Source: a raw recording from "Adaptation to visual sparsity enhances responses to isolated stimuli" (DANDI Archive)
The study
The authors image genetically targeted neurons of the motion-vision pathways in living, head-fixed Drosophila viewing light and dark patterns. They ask whether and how these cells adapt to stimulus sparsity, that is, whether contrast changes are rare and isolated or dense. The optic lobe has repeating columns serving neighbouring points of visual space, and ON (brightening) and OFF (darkening) pathways.

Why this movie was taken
It is one of many recordings collected to compare visual responses across cell types; it was not chosen for what it shows and may be uneventful. A female, 2-7 days old, expresses iGluSnFR under R19F01 in Mi1, ON-pathway medulla cells; brighter means more glutamate reaching them. One two-photon plane, 930 nm excitation. Top: fluorescence, background-subtracted. Bottom: difference from each pixel's clip median (grey none, white brighter, black dimmer), more heavily smoothed. The clip is the first minute of 15 min, 0 to 59.62 s, 156 frames, each averaging 5 raw frames at a stated 13 frames/s (about 0.38 s per frame; the file also carries a conflicting rate of 3), so faster changes are blurred. Stimulus identity and times are not recorded; scale unknown; orientation may be rotated or mirrored. Speckle is photon noise, paired black and white edges may be tissue motion, and faint stripes stray stimulus light. No extra motion or bleaching correction was made.

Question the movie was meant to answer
Does the glutamate signal at Mi1 cells change during visual stimulation, and if so where, when and in which direction?

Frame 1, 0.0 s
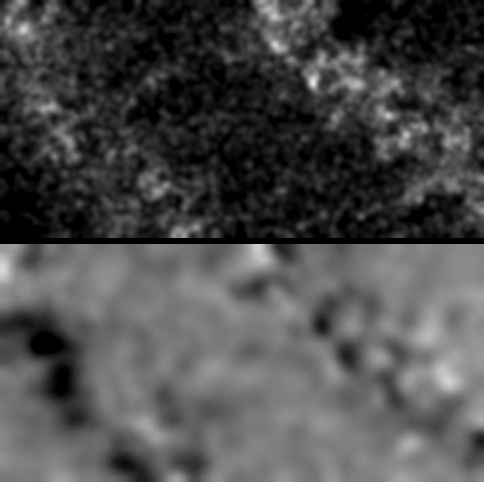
Mi1 neurons repeat once per medulla column, carrying brightness signals toward T4, the first direction-selective cells of the ON pathway. From other work, their main input, L1, releases glutamate, which inhibits Mi1 partly through the chloride channel GluClα, with GABA receptors sharing the job. Light hyperpolarizes L1, so glutamate falls and Mi1 is released from inhibition; darkening does the opposite. Glutamate at Mi1 dendrites (layers M1 and M5) follows this rule, whereas at the terminals (M9/10) it rises weakly to both [PMC6845231]. Here iGluSnFR reports glutamate arriving at the Mi1 membrane, not Mi1's own voltage or output. The experiment asks whether that input changes with contrast, and ultimately whether it adapts when contrast events are sparse or dense.

Two bands of patchy sensor-bearing arbors flank a dimmer zone, probably Mi1 arbors in different layers, with clumps perhaps reflecting columns.

At the start a row of neighbouring patches along one band lies about a third below its clip median, without matching bright partners. The other band is on average about a tenth low too, with mixed spots. Low glutamate could explain the row, but a fall in both bands in the very first sample could also be a start-of-recording effect, so no visual response is established.

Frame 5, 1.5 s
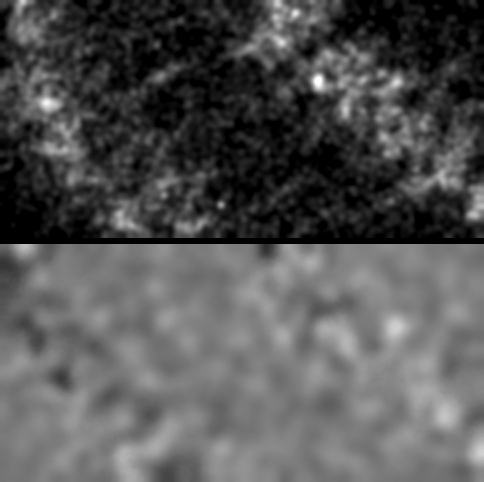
The Mi1 arbors that began below their median recover most of the way within 0.4 s, and by 1.5 s the row is only slightly low. Glutamate rising after a fall could do this, as when L1 resumes release once light dims. The opposite band also climbs back to its usual level in that first 0.4 s, so at least part of the early deficit was shared by both layers and may belong to the start of the recording rather than to L1.

The arbors stay close to their usual positions throughout, so sideways displacement is not the main explanation, although small bright and dark edges show slight jitter. A thin neurite becomes clearer in the dim zone, extending from one band toward the other. It is probably an Mi1 axon linking arbors in different medulla layers.

The early deficit is therefore weak evidence for a visual response. By 1.5 s only scattered small deviations remain, with no coordinated change across columns.

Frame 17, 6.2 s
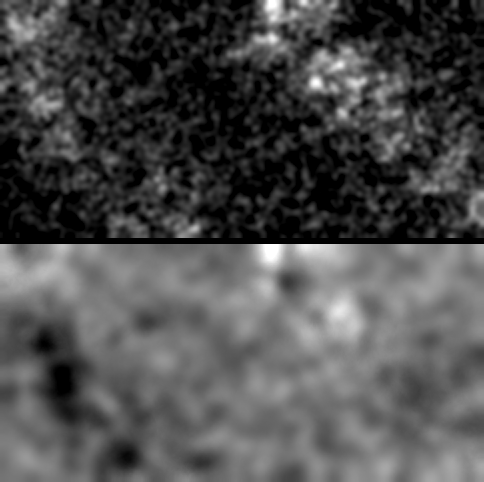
Glutamate reaching Mi1 arbors along one band falls twice here, in step across neighbours, and the falls very probably answer light. The row sits near its median until 3.5 s, drops to about a third below it at 3.8 to 4.2 s, is back by 4.6 s, starts down again at 5.8 s and is low at 6.2 s. Both dips lack matching bright edges, the arbors dim without leaving their places, and most of the opposite band keeps its signal, so movement is unlikely.

The whole field becomes grainier with each dip, even where there is no tissue. That is what extra photons from a lit stimulus screen would add, so glutamate falls when light arrives. This is the sign expected if brightening hyperpolarizes L1, cuts its release and relieves Mi1 of inhibition. The opening dip had no such grain and is a different case. The responding band may hold L1-recipient arbors, and the other mainly Mi1 terminals. The two falls begin about 2 s apart.

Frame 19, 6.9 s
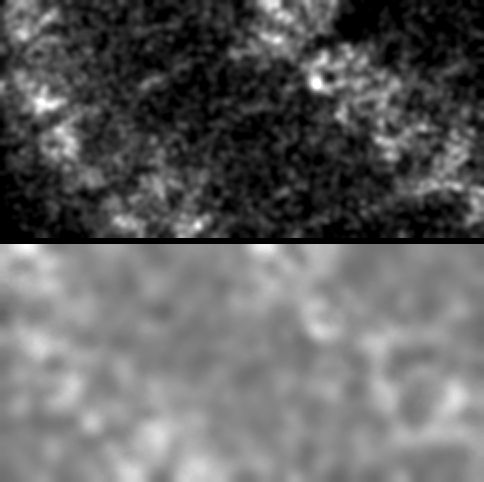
Glutamate at the row of Mi1 arbors stays low through 6.5 s, then climbs above its usual level within one sample as the light goes off. At 6.5 s the deepest loss sits in one or two patches, with weaker dimming in their neighbours, and the field is still grainy. By 6.9 s the grain has fallen and the whole row is roughly a fifth above its median. If L1 is the source, its terminals depolarize as light dims, release resumes and Mi1 is inhibited again. The excess could be an OFF response, a brief surplus of release beyond rest.

The rise is not confined to this row: the opposite band brightens too, by about a seventh, while both bands keep their positions to within about a pixel or two. A shared glutamate rise at light OFF would fit, since in other work Mi1 terminals as well as dendrites see more glutamate when light dims [PMC6845231]. One sample cannot exclude a small focus change adding to it.

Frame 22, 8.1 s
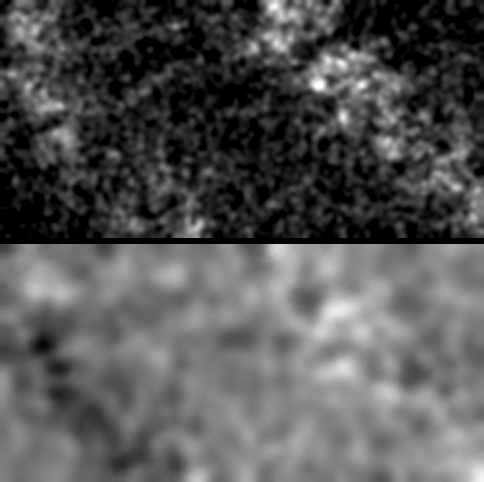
Glutamate reaching the same row of Mi1 arbors falls again, the third such dip. The excess at 6.9 s is largely gone by 7.3 s, the fall starts at one or two patches by 7.7 s, and by 8.1 s a chain of neighbours lies well below its median. The opposite band does not fall with it, and parts of it are modestly brighter, so a loss of sensor signal across the whole plane is unlikely.

The arbors keep their places as they dim, so tissue shift explains little of it. The field turns grainier again in step with the loss, including where there is no tissue, as stray light from a brightening stimulus would do. If so, brightening is reducing L1 release and disinhibiting Mi1. Subtracting that light as background cannot make the dip: the dim zone between the bands hardly changes.

The three dips begin about 2 s apart, at 3.8, 5.8 and 7.7 to 8.1 s, the spacing a repeating flash would give. Three cycles are too few to judge adaptation.

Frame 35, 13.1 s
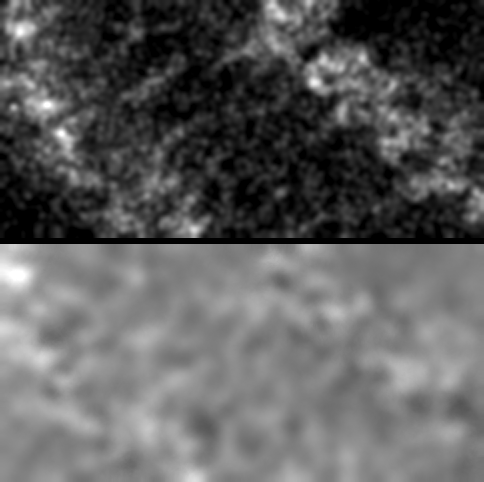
Glutamate along the row of Mi1 arbors falls twice more, completing five evenly spaced dips. The third dip lasts through 8.5 s, and the row is at or slightly above its median from 8.8 to 9.6 s. It drops by about a third at 10.0 and 10.4 s, is partly recovered at 10.8 s, when only one patch remains clearly low, and is modestly high at 11.2 s. It falls again from 11.9 to 12.7 s and by 13.1 s several arbors sit above their median.

Each fall involves most of the row, deepest in the same patches, while the arbors keep their places and most of the opposite band holds its signal. The field's grain rises and falls with it, about every 2 s, as a light flashing on for roughly a second and off for another would give. L1 terminals releasing less during each flash explain the sign. The row's brief excess after each dip fits release rising at light off. So far the later dips are about as deep as the first, so there is no sign of adaptation to the flashes.

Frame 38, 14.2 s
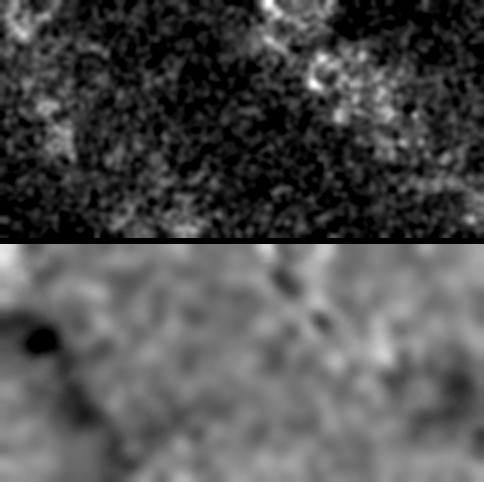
Glutamate at the row of Mi1 arbors falls for a sixth time, again about 2 s after the last fall began. The excess at 13.1 s is mostly gone by 13.5 s. At 13.8 s the first deficits appear in the patches that usually lead, beside a brighter inner edge, and by 14.2 s most of the row is low, with no matching gain. The affected arbors remain recognisable at their 13.1 s positions but dimmer, and they have not measurably shifted, so a change in glutamate is a better explanation than movement.

The grain of stray stimulus light returns together with the loss. If L1 is the source, brightening is reducing its release and relieving Mi1 of inhibition. The partial fall at 13.8 s is what a light step inside that sample would produce once averaged over 0.4 s. One arbor at the row's end stays near its median, so not every column shares the fall: it may look at an unlit part of the scene or sit in another layer. Part of the opposite band dims weakly too.

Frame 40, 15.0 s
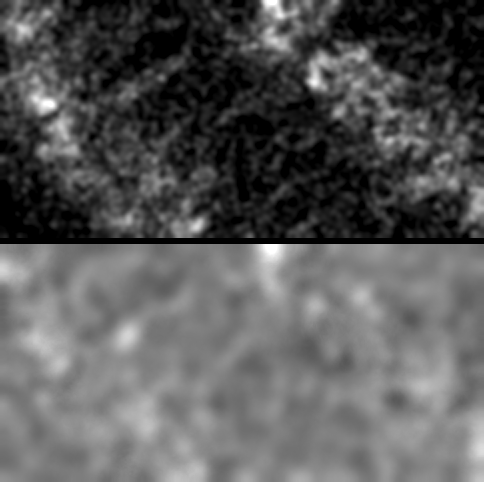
Glutamate at the row of Mi1 arbors stays low for another sample, then returns quickly above its usual level. At 14.6 s the deepest patch has partly recovered, but its neighbours remain dim and the loss reaches a patch farther along the row. By 15.0 s most of these arbors are modestly above their median and the grain has eased. If L1 is the source, its terminals depolarize as light dims, so release resumes and Mi1 is inhibited again. The uneven recovery at 14.6 s could reflect columns differing slightly in their response, though photon noise is highest during these bright phases.

Some small dark streaks cross the opposite band at 14.6 s, but its position and the row's are unchanged to within about a pixel or two, so movement contributes little. The neurite also sharpens by 15.0 s, as expected once stray light no longer buries it in noise. The excess after this dip, like those at 6.9 and 13.1 s, recurs at the same phase, which supports a small OFF response at these arbors.

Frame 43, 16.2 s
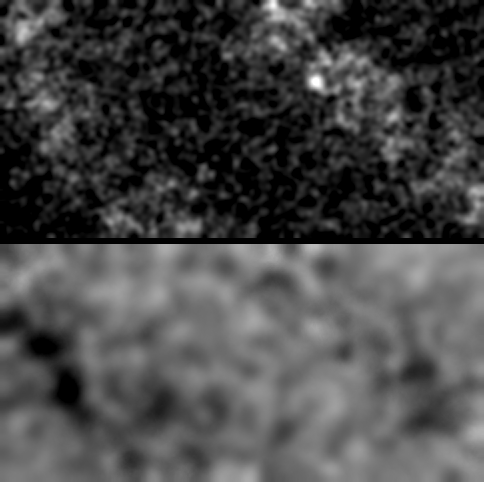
Glutamate at the row of Mi1 arbors falls sharply again, within one sample, the seventh fall in a regular series. The row is close to its median at 15.4 s, and one arbor patch is clearly above it at 15.8 s. By 16.2 s that patch and its neighbours are about a third below, with weaker losses farther along the row. If L1 is the source, its terminals are cutting release as light brightens, freeing Mi1 from glutamate's inhibition. The grain of stray light returns at the same moment.

The row's end arbor again keeps its signal. Part of the opposite band dims too, mainly toward its far end, which has dipped weakly in step with the row, while its nearer arbors hardly change. The arbors stay in place throughout.

The falls at 3.8, 6.2, 8.1, 10.0, 11.9, 14.2 and 16.2 s follow a period close to 2 s, and the seventh is as deep as the first. A repeating light, not rhythmic movement, best sets this pace, and seven flashes have produced no measurable adaptation of this input.

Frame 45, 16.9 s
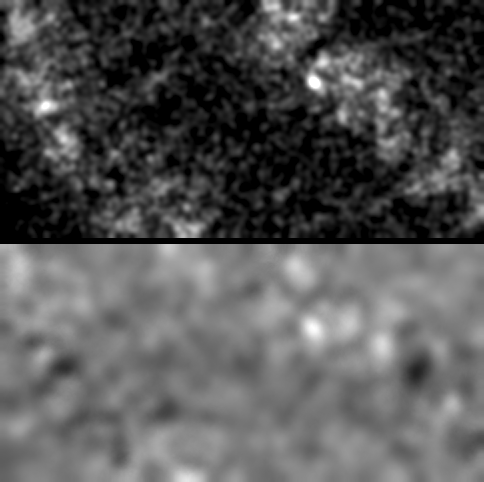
Glutamate at the row of Mi1 arbors stays low through a second sample, then recovers. At 16.5 s two neighbouring patches remain far below their median, though over a smaller area, and the loss spreads a little farther along the row. By 16.9 s most of the row is near its median. If L1 is the source, the low phase is reduced release, ended by depolarization of its terminals as light dims. Like the earlier dips, it lasts about two samples, which fits a light kept on for a fixed time of close to a second.

This recovery shows no overshoot, unlike those at 6.9, 13.1 and 15.0 s, perhaps because the light ended partway through this sample, when some grain remained. In the opposite band, several arbors gain signal at 16.5 s while the row is still low, so the two bands do not simply dim together. Those arbors brighten further by 16.9 s, but an adjacent dark spot suggests slight jitter.

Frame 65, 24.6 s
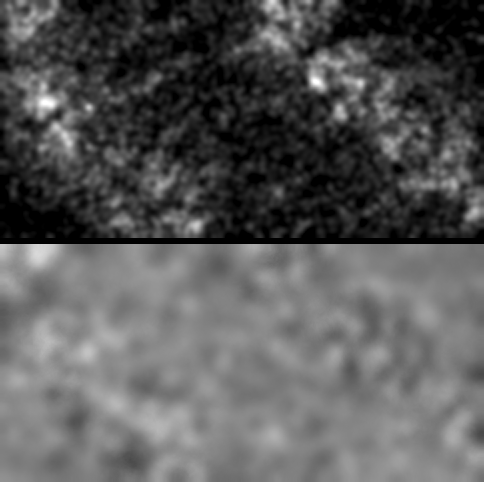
Glutamate reaching the Mi1 arbors stays near its usual level from 17.3 to 24.6 s: the 2 s rhythm of falls has stopped. In every sample the row's mean remains within a few percent of its median, and single arbors vary only modestly, as when part of the row is slightly high at 20.4, 21.9 and 24.6 s. If L1 supplies this signal, its release is back at a steady rate, leaving inhibition of Mi1 steady too.

The field is also less grainy, with no further pulses, so the flashes themselves have ended. The quiet therefore reflects a change of stimulus rather than adaptation: a response that had adapted would have shrunk while the light went on flashing. The neurite stays visible now that stray light no longer obscures it.

The opposite band shows mostly small bright and dark pairs, as slight displacement would, plus a brief local deficit at one end at 23.5 s that the row does not share.

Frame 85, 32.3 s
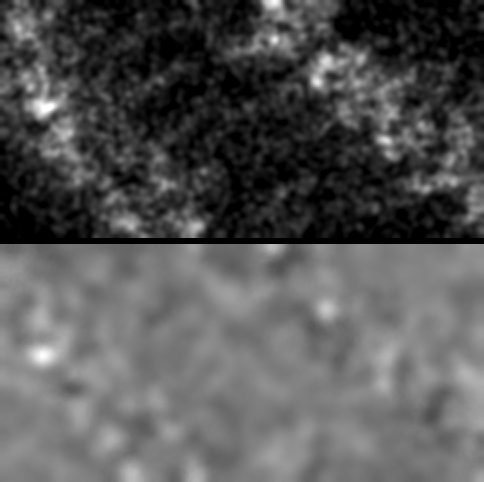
A brief fall of glutamate sweeps along the row of Mi1 arbors between 27.7 and 28.8 s. It starts in one patch at 27.7 s, deepens across that patch and its neighbours at 28.1 s, and by 28.5 s has moved to arbors farther along, while the first patch swings well above its median. By 28.8 s only the far arbors are still low. The arbors keep their places and outlines as they dim, so tissue movement does not explain it.

Neighbouring columns look at neighbouring points of space, so a bright edge or bar crossing the view would lower L1 release column by column, with release rising behind it as light leaves. Stray light rises only faintly, as for a small object. Flies recorded under the same protocol show similar sweeps within about a second of this time, so a visual stimulus is the likely cause.

The end arbor is bright at 28.1 to 28.5 s, and the opposite band shows no comparable fall. The single bright arbors at 31.2 and 32.3 s are small and not shared by their neighbours.

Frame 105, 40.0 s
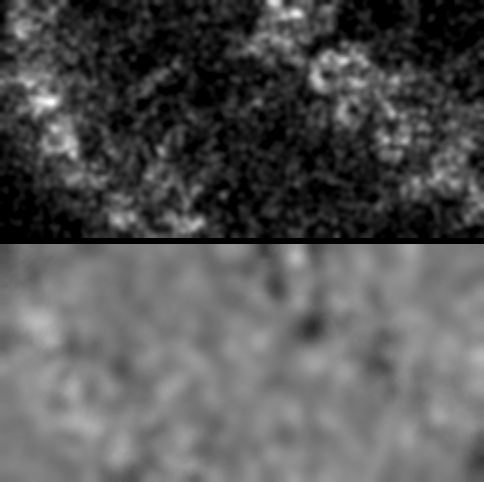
Glutamate along the row of Mi1 arbors falls once here, at 37.7 s, and the fall travels. Several neighbouring patches drop by up to about 40% at 37.7 s while arbors farther along are bright. By 38.1 s the first patches have recovered past their median and the loss has shifted toward the row's near end, whose last arbor is then bright at 38.5 s. The arbors dim in place, so movement is unlikely. The order is opposite to that at 28 s, as if a bright edge crossed the columns in the reverse direction, reducing L1 release in turn.

Other deficits are small: near the end of the opposite band at 36.2 s, among its middle arbors at 38.8 s and at an arbor's edge at 40.0 s. Most have bright neighbours, so slight displacement probably explains them.

By 40.0 s several arbors of the opposite band look like rings around dimmer cores, probably sensor-bearing Mi1 membrane surrounding unlabelled axons in a column, though noise could exaggerate this.

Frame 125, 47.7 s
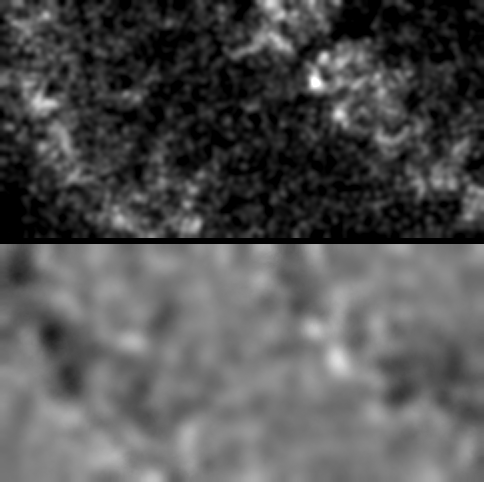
Glutamate falls across the row of Mi1 arbors from 46.9 to 47.7 s, after a long quiet stretch. Two patches drop first at 46.9 s, the loss spreads along the row at 47.3 s, when the row's mean is about a fifth below its median, and by 47.7 s the row is partly recovered while the end arbor has dimmed. The arbors stay in their usual places to within a few pixels, so a fall in glutamate explains this better than displacement. Brightening seen by these columns would lower L1 release and relieve Mi1 of inhibition, and the loss reaching the end arbor last suggests an edge passing from column to column.

This fall comes about 10 s after that at 37.7 s, which in turn followed that at 28.1 s by about 10 s, so a slower stimulus has probably replaced the flashes.

At 47.7 s the opposite band changes in mixed directions, two neighbouring spots bright and arbors farther along dim, which slight jitter or local input could give. The row's end arbor flickered modestly low from 45.0 s without staying low.

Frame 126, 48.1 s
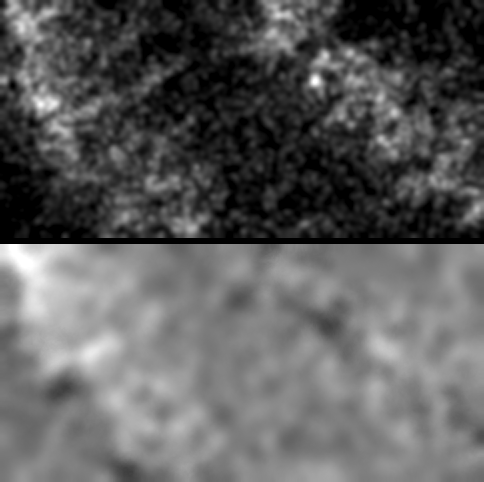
The Mi1 arbor at the row's end swings from below to well above its median within about 0.4 s, probably as glutamate rebounds behind the fall that just crossed the row. It is roughly 40% high at 48.1 s, while most of the row has returned to near its median and one patch is still slightly low. The low phase reached this arbor last, and its rise follows directly, as when light leaves those columns: L1 depolarizes, releases more and inhibits Mi1 again. The same order, loss then gain, marked the passage at 28 s.

The arbors and the neurite sit within a few pixels of their usual places, so a tissue jolt is not needed, though the diffuse gain on the row's inner side lacks a clear source and a small focus change could add to it. A bright piece where the neurite meets the band lies beside a dark patch, which slight displacement would also give. In the opposite band the bright spots fade and arcs close back into rings.

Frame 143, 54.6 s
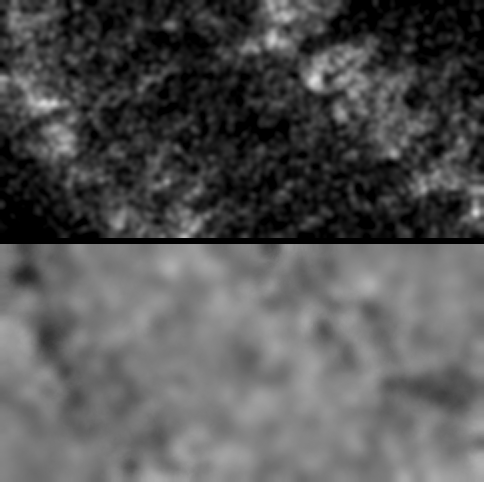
Glutamate reaching the Mi1 arbors is back near its usual level by 49.2 s: the strong gain at the row's end has gone, as a short pulse of L1 release would end. Neither band then changes as a whole through 53.8 s.

At 54.6 s the row shows a chain of modest deficits along its inner side, with weak gains on its outer side. A small outward shift of the arbors explains part of this pattern, but the mean of the row is also down by about a tenth and the end arbor by more, so a fall in glutamate, as brightening would cause by reducing L1 release, may be starting. In the opposite band, an elongated deficit opens beside a clearer ring of Mi1 membrane, with only weak bright partners, but its mean hardly changes. One sample cannot separate a beginning response from slight movement here.

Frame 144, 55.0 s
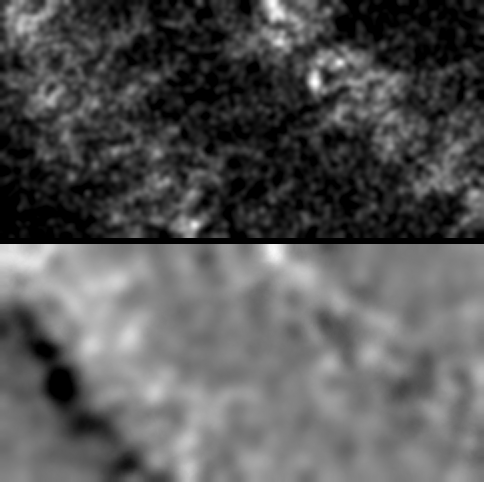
Glutamate falls sharply across most of the row of Mi1 arbors, in a single sample. From near one end to the far arbors, patches are down by 20 to 40 display units, and the row's mean is about 30% below its median, nearly as deep as in the flash dips of the first 17 s. Only the end arbor is high. The compact arbors are still in their usual places but dim, so their apparent swing inward is probably an illusion: their signal has dropped while a diffuse gain appears on the inner side.

Brightening that reaches many columns almost at once would reduce L1 release and relieve Mi1 of inhibition, whereas the 28 and 37.7 s falls travelled, so this edge may run parallel to the row. A few flies recorded under the same protocol also dim within about a second of this time. The inner gain remains unexplained: finer branches seeing more glutamate, or a slight focus change, could give it.

The opposite band keeps its shape and mean signal, its ring of membrane nearly in place.

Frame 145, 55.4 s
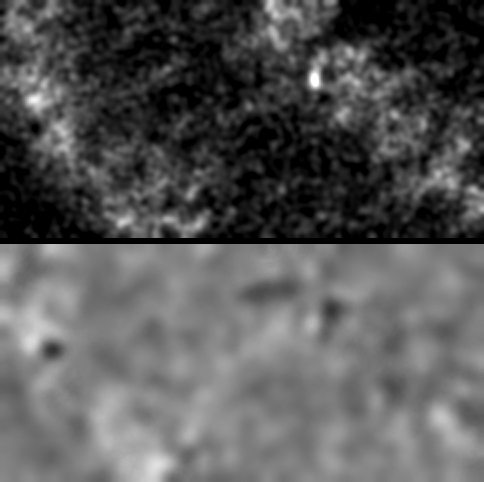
Glutamate at the row of Mi1 arbors returns to its usual level within about 0.4 s, and the 55.0 s fall therefore lasted roughly one sample. The chain of deep losses is gone, the compact arbors are bright again where they had dimmed, and the far arbors are modestly above their median. If L1 is the source, it has resumed release as light left these columns. The inner-side gains have mostly gone too.

Some displacement is present in this sample, about three pixels at the two main patches, which would explain the small dark spot beside one bright arbor, but it is too little to have made the deep losses of 55.0 s. In the opposite band one edge of the ring stays bright while the rest is less distinct, with only local deficits nearby.

A fall confined to one row, lost and regained within a second while the other band barely changes, is how the early light-driven dips behaved, though a single event cannot prove the cause.

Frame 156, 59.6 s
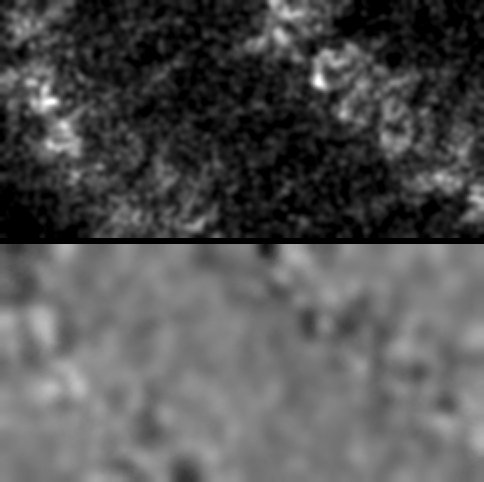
Mi1 arbors show no further fall or rise in glutamate shared along the row; the changes after 55.8 s are mostly movement. Around 56.5 to 56.9 s both bands and the neurite shift together by about 3 to 6 pixels and then partly return, so deficits along the row's outer side, the dark end of that row and paired edges in the opposite band all appear at once. Two neighbouring arbors stay modestly high in most samples from 56.2 s, which the residual shift can explain, although a small rise of L1 release after the 55.0 s fall could add to it.

This movement shows what a real shift looks like here: fine bright and dark pairs in both bands, not a deep loss confined to one row. The opposite band's rings are crisp by 59.6 s, with dim cores probably holding unlabelled axons.

Over this minute, the early 2 s dips are the clearest glutamate responses, locked to stray stimulus light and undiminished over seven cycles. The later brief falls, near 28, 38, 47 and 55 s, are probably responses too. Adaptation to sparse or dense contrast is not tested.

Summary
Mi1 neurons carry brightness signals through the medulla toward direction-selective T4 cells. From other work, their main input, L1, releases glutamate that inhibits Mi1, partly through GluClα; at Mi1 dendrites light lowers this glutamate and darkening raises it, while at the terminals it rises weakly to both [PMC6845231]. Here iGluSnFR reports glutamate at the Mi1 membrane. Two bands of arbors are in view, probably different medulla layers.

From 3.8 to 16.9 s, one row of arbors fell about 25 to 35% below its median seven times, every 2.05 s, for roughly a second each: from about 3.8, 5.8, 8.1, 10.0, 11.9, 14.2 and 16.2 s. Between falls it returned to, or modestly above, its usual level. The rhythm then stopped. Brief falls followed at 28.1, 37.7, 46.9–47.7 and 55.0 s; those at 28 and 38 s travelled along the row, in opposite directions. At 56.5–56.9 s the whole field shifted slightly.

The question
Yes, the glutamate signal changes, mainly downward, in one band of Mi1 arbors. Stimulus times are not recorded, but photon noise from stray light rises with each early fall, even outside tissue, so light itself marks the stimulus: glutamate falls while light is on and recovers, often with a small overshoot, when it goes off. The arbors dim in place, so movement is not the cause, and four other Mi1 recordings show the same noise pulses at nearly the same times, with arbors falling in step. Most of the opposite band changes little; its far end dips weakly. The sign fits brightening reducing L1 release onto Mi1 dendrites. The seventh fall is as deep as the first, so seven flashes caused no measurable adaptation. Adaptation to sparse or dense contrast is untested. The low row in the first sample carried no stray light and dimmed both bands, so it may be a start-of-recording effect.

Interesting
The falls at 28 and 38 s pass from arbor to arbor within about a second, with brightening behind, and reverse direction between events. Neighbouring columns view neighbouring points, so a bright edge or bar moving across the scene would do this. Similar events occur within about a second in three of the four other flies. Confidence is moderate: each sweep spans only a few samples. Full-rate traces per arbor, aligned to stimulus position and direction, would test it.

Falls are uneven: the row responds strongly, its end arbor and most of the opposite band hardly at all. The opposite band may be Mi1 terminals, where glutamate responds weakly, and the end arbor may view an unlit region. Confidence is moderate for the layers, low for the end arbor. A layer marker, receptive fields mapped per arbor, and L1 silencing would test this.

In the opposite band, arbors form rings around dim cores, clearest at 59.6 s. Sensor-bearing Mi1 membrane may surround unlabelled axons of the same column. I am fairly confident of the rings, less so of the cores' identity. A second-colour L1 label, or comparison with the connectome, could identify them.

